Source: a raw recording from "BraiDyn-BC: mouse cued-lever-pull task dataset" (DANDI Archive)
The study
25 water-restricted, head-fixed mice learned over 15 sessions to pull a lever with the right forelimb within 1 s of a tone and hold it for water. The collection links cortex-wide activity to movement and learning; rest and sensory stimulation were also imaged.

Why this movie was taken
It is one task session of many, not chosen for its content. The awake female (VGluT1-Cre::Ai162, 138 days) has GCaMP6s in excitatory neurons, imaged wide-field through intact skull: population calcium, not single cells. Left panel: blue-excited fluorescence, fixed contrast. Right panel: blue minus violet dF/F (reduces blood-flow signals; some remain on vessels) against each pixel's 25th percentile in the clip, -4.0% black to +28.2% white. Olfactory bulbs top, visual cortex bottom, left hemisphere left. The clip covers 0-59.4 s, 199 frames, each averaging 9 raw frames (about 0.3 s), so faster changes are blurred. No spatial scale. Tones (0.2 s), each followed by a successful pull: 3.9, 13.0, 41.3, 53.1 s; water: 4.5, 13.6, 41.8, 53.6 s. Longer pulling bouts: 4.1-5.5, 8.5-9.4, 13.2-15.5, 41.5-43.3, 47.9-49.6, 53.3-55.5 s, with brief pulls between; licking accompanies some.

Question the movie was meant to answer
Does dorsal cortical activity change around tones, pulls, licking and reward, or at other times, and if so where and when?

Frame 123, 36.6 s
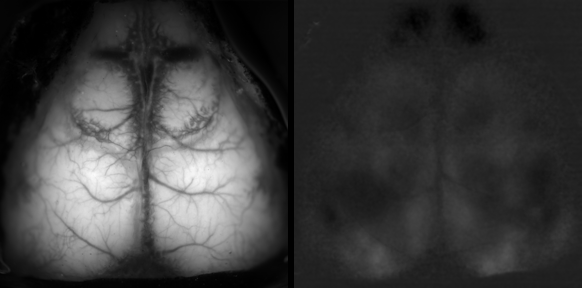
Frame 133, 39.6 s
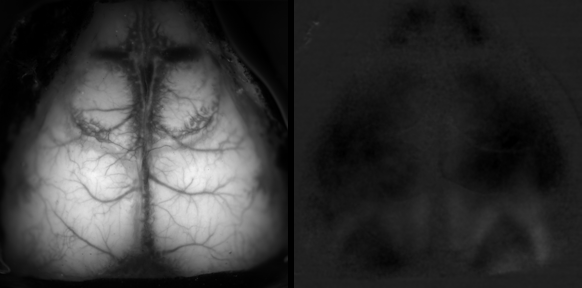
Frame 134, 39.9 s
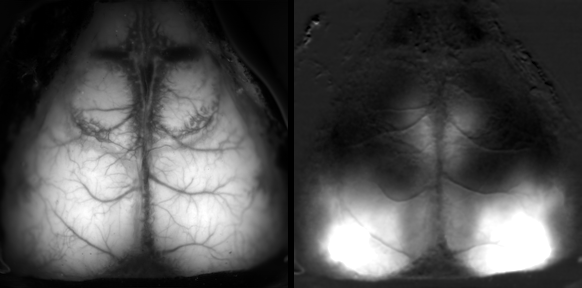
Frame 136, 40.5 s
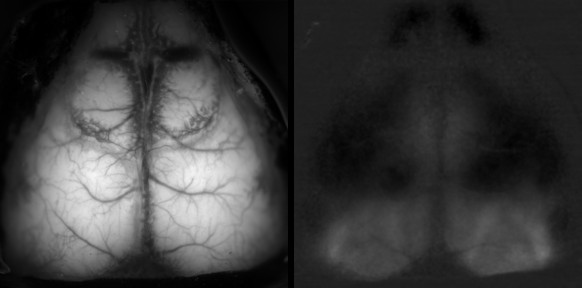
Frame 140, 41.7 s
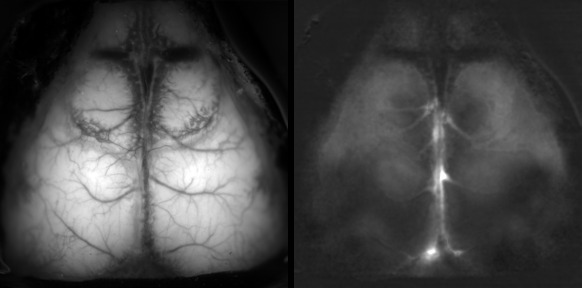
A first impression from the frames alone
Very large, abrupt bilateral visual burst while the mouse is nearly still. Seen: at 39.9 s both visual cortices pass the +28.2% display limit within one 0.3 s frame. Medial frontal and retrosplenial cortex rise less, while parietal limb cortex and the bulbs stay dark. By 40.5 s only a few percent remains. Earlier notes record no pull or lick, a near-minimal load signal, and similar bursts in this mouse's rest and day-1 recordings. Inference: candidates are a sudden light change, a blink or large eye movement, a strong spontaneous or PGO-like volley, or an abnormal synchronous discharge in this GCaMP6 line. Abnormal events reported in other GCaMP6 lines usually spared visual cortex, so a visually centred form would be unusual.

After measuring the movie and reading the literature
Brief bilateral visual-cortex burst in darkness
In a mouse sitting in the dark about 1.4 s before a tone it answered correctly, both visual cortices lit up together within a third of a second and faded within a second; 12 similar visually centred bursts were found in two other one-minute clips of this mouse, but their trigger is unknown.

The tests that would settle the cause (eye video, field potential, native-rate width) could not be run here, so cause is untested. Stillness as a condition was tested and not supported: over 13 bursts load rank does not differ from chance, and 3 of 10 day-1 bursts fall near a pull (p = 0.35).

The event itself is real. At 39.9 s both visual cortices of this awake mouse rose from about 0 to 26-28% dF/F within one 0.3 s frame, were near 5% at 40.5 s, and fell to about -4% by 41.4 s. The next largest jump in the minute is under a third of the size. Retrosplenial and medial frontal cortex joined weakly, limb cortex barely, the bulbs not at all. The nearly unclipped left panel gives peaks of 30-34%.

It is not an optical accident. Pixels outside the brain and the inferred violet signal show no matching rise. Averaging nine frames blurs the event but could not make it. The whole image, bone included, does shift 0.3 pixel, worth about 0.5% of signal. In 6 of 6 movies the shift follows posterior against anterior activity at zero lag. The authors registered on the calcium channel, so I infer bright cortex biases the registration, a caution for users of these data.

Twelve more visually centred bursts occur in this mouse, two at rest and ten on day 1. By a looser size-and-width test, 4 of 5 other movies and 3 of 4 mice have events; #130's are broader, #116's is weaker and right-sided, #73 has none. An undershoot follows in 11 of 12 measurable bursts, far beyond chance. Against a distinct class: the map also appears in 5 of 120 small rises, some bursts are lopsided, and others grade into whole-cortex events.

I favour a spontaneous visual-network burst (50%). Darkness and shielding make a flash unlikely; the correct tone response 1.4 s later makes sleep very unlikely. Eye movement (22%) remains open because saccades drive V1 without retinal input. So does an interictal-like event (20%): size, brevity and the day-1 rate overlap the nearest paper, PMC5604087, whose events favour antero-lateral cortex.

The source passages read do not describe such bursts. Spontaneous motifs, occipital transients and visual 5-Hz bouts are known. What is left as new is the visual centring in one Ai162 mouse.

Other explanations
1. EYE MOVEMENT OR BLINK (about 22%; not testable here). For: V1 responds to saccades even in TTX-blinded mice, about 3 saccades per minute (PMC9534749), so darkness does not exclude it. Against: those responses are direction-selective and mixed across neurons, while this is large and hemisphere-wide; PMC9653484 found no link of burst eye movements with its occipital pattern in wakefulness.
2. INTERICTAL-LIKE EVENT OF A GCaMP6/tTA LINE (about 20%; needs field potential and native-rate width). For: >10% dF/F, brief, bilateral, large-narrow group; 10 visually centred bursts in the day-1 minute (0.17/s), inside the published ~0.1-0.5 Hz. Against: published events are largest antero-laterally and typically absent or weaker in visual cortex; here amplitude, spread and spacing vary (day-1 intervals 2.4-12.3 s, CV 0.47) and the main clip has one.
3. LIGHT FLASH OR LEAK (about 5%). Against: darkness, shielding, no step outside the brain, irregular recurrence, lopsided and whole-cortex variants. A weak flash seen by the eyes is not fully excluded.
4. SLEEP OR PGO-LIKE VOLLEY (about 2%). For: occipital-retrosplenial map with low sensorimotor activity. Against: a correct tone response 1.4 s later. No EEG.
5. IMAGE-MOTION ARTEFACT (<1% for the burst). The 0.3 px shift is far too small. Shift tracks cortical activity best at zero lag in all 6 movies (R2 0.55-0.80) and bone moves nearly as much as cortex (0.30 against 0.31-0.35). The authors estimate displacement on blue and apply it to both channels, so activity-biased registration is likely; unregistered raw frames are needed to rule out true head movement.

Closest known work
NEAREST, PMC5604087 (passages opened): large brief bilateral events in GCaMP6 mice, ~0.1-0.5 Hz, >10% dF/F. Same: size, brevity, symmetry. Differs: antero-lateral focus, usually absent or lower in visual cortex. The passages returned did not list Ai162. LEFT AS NEW: the visual centring and undershoot in one Ai162 mouse, cause unknown.
PMC9653484 (passages opened): transient occipital/retrosplenial activation with low sensorimotor activity, dominant in REM, less common in wake. Differs: strongest in retrosplenial cortex, REM-linked; here visual-centred in a responsive mouse.
PMC9534749 (passages opened): saccade-driven V1 activity without visual input. Differs: single units, no cortex-wide burst.
PMC12894671 (passages opened): spontaneous 5-Hz bouts in V1, evoked ones shared by retrosplenial cortex, awake voltage imaging. Differs: oscillation bouts, which 0.3 s frames cannot show.
PMC10592480 (passages opened): visual cortex activation at locomotion onset; resting fluctuations. Differs: movement-linked or slower.
PMC5328594 (passages opened): spontaneous cortical motifs in awake and anaesthetised mice. Differs: no large visual bursts in the passages returned.
PMC9876570 (search opening only): cortical activity around awake ripples, strongest in retrosplenial cortex.

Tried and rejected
Light step outside the brain: not found. Violet rise: not found; inferred violet falls about 1-3%. Saturation hiding a much larger peak: left panel shows about 30-34%. Motion as source: rejected, about -0.5%. Residual shift in the difference panel: about zero over frontal cortex, -0.12 to 0.23 px in dim bone, uninformative because one vector is applied to both channels. Low load: no relation. Pulls: no relation. Low bulb signal: not general. Tone-evoked: in the main clip the next tone is 1.4 s later; on day 1 one of four tones (50.6 s) coincides with a burst at 50.7 s, so one of the 10 could be tone-related. Map specificity: partial, 5 of 120 small rises also match. Hemisphere or area lag: not resolvable at 0.3 s. The eleventh literature search was refused.

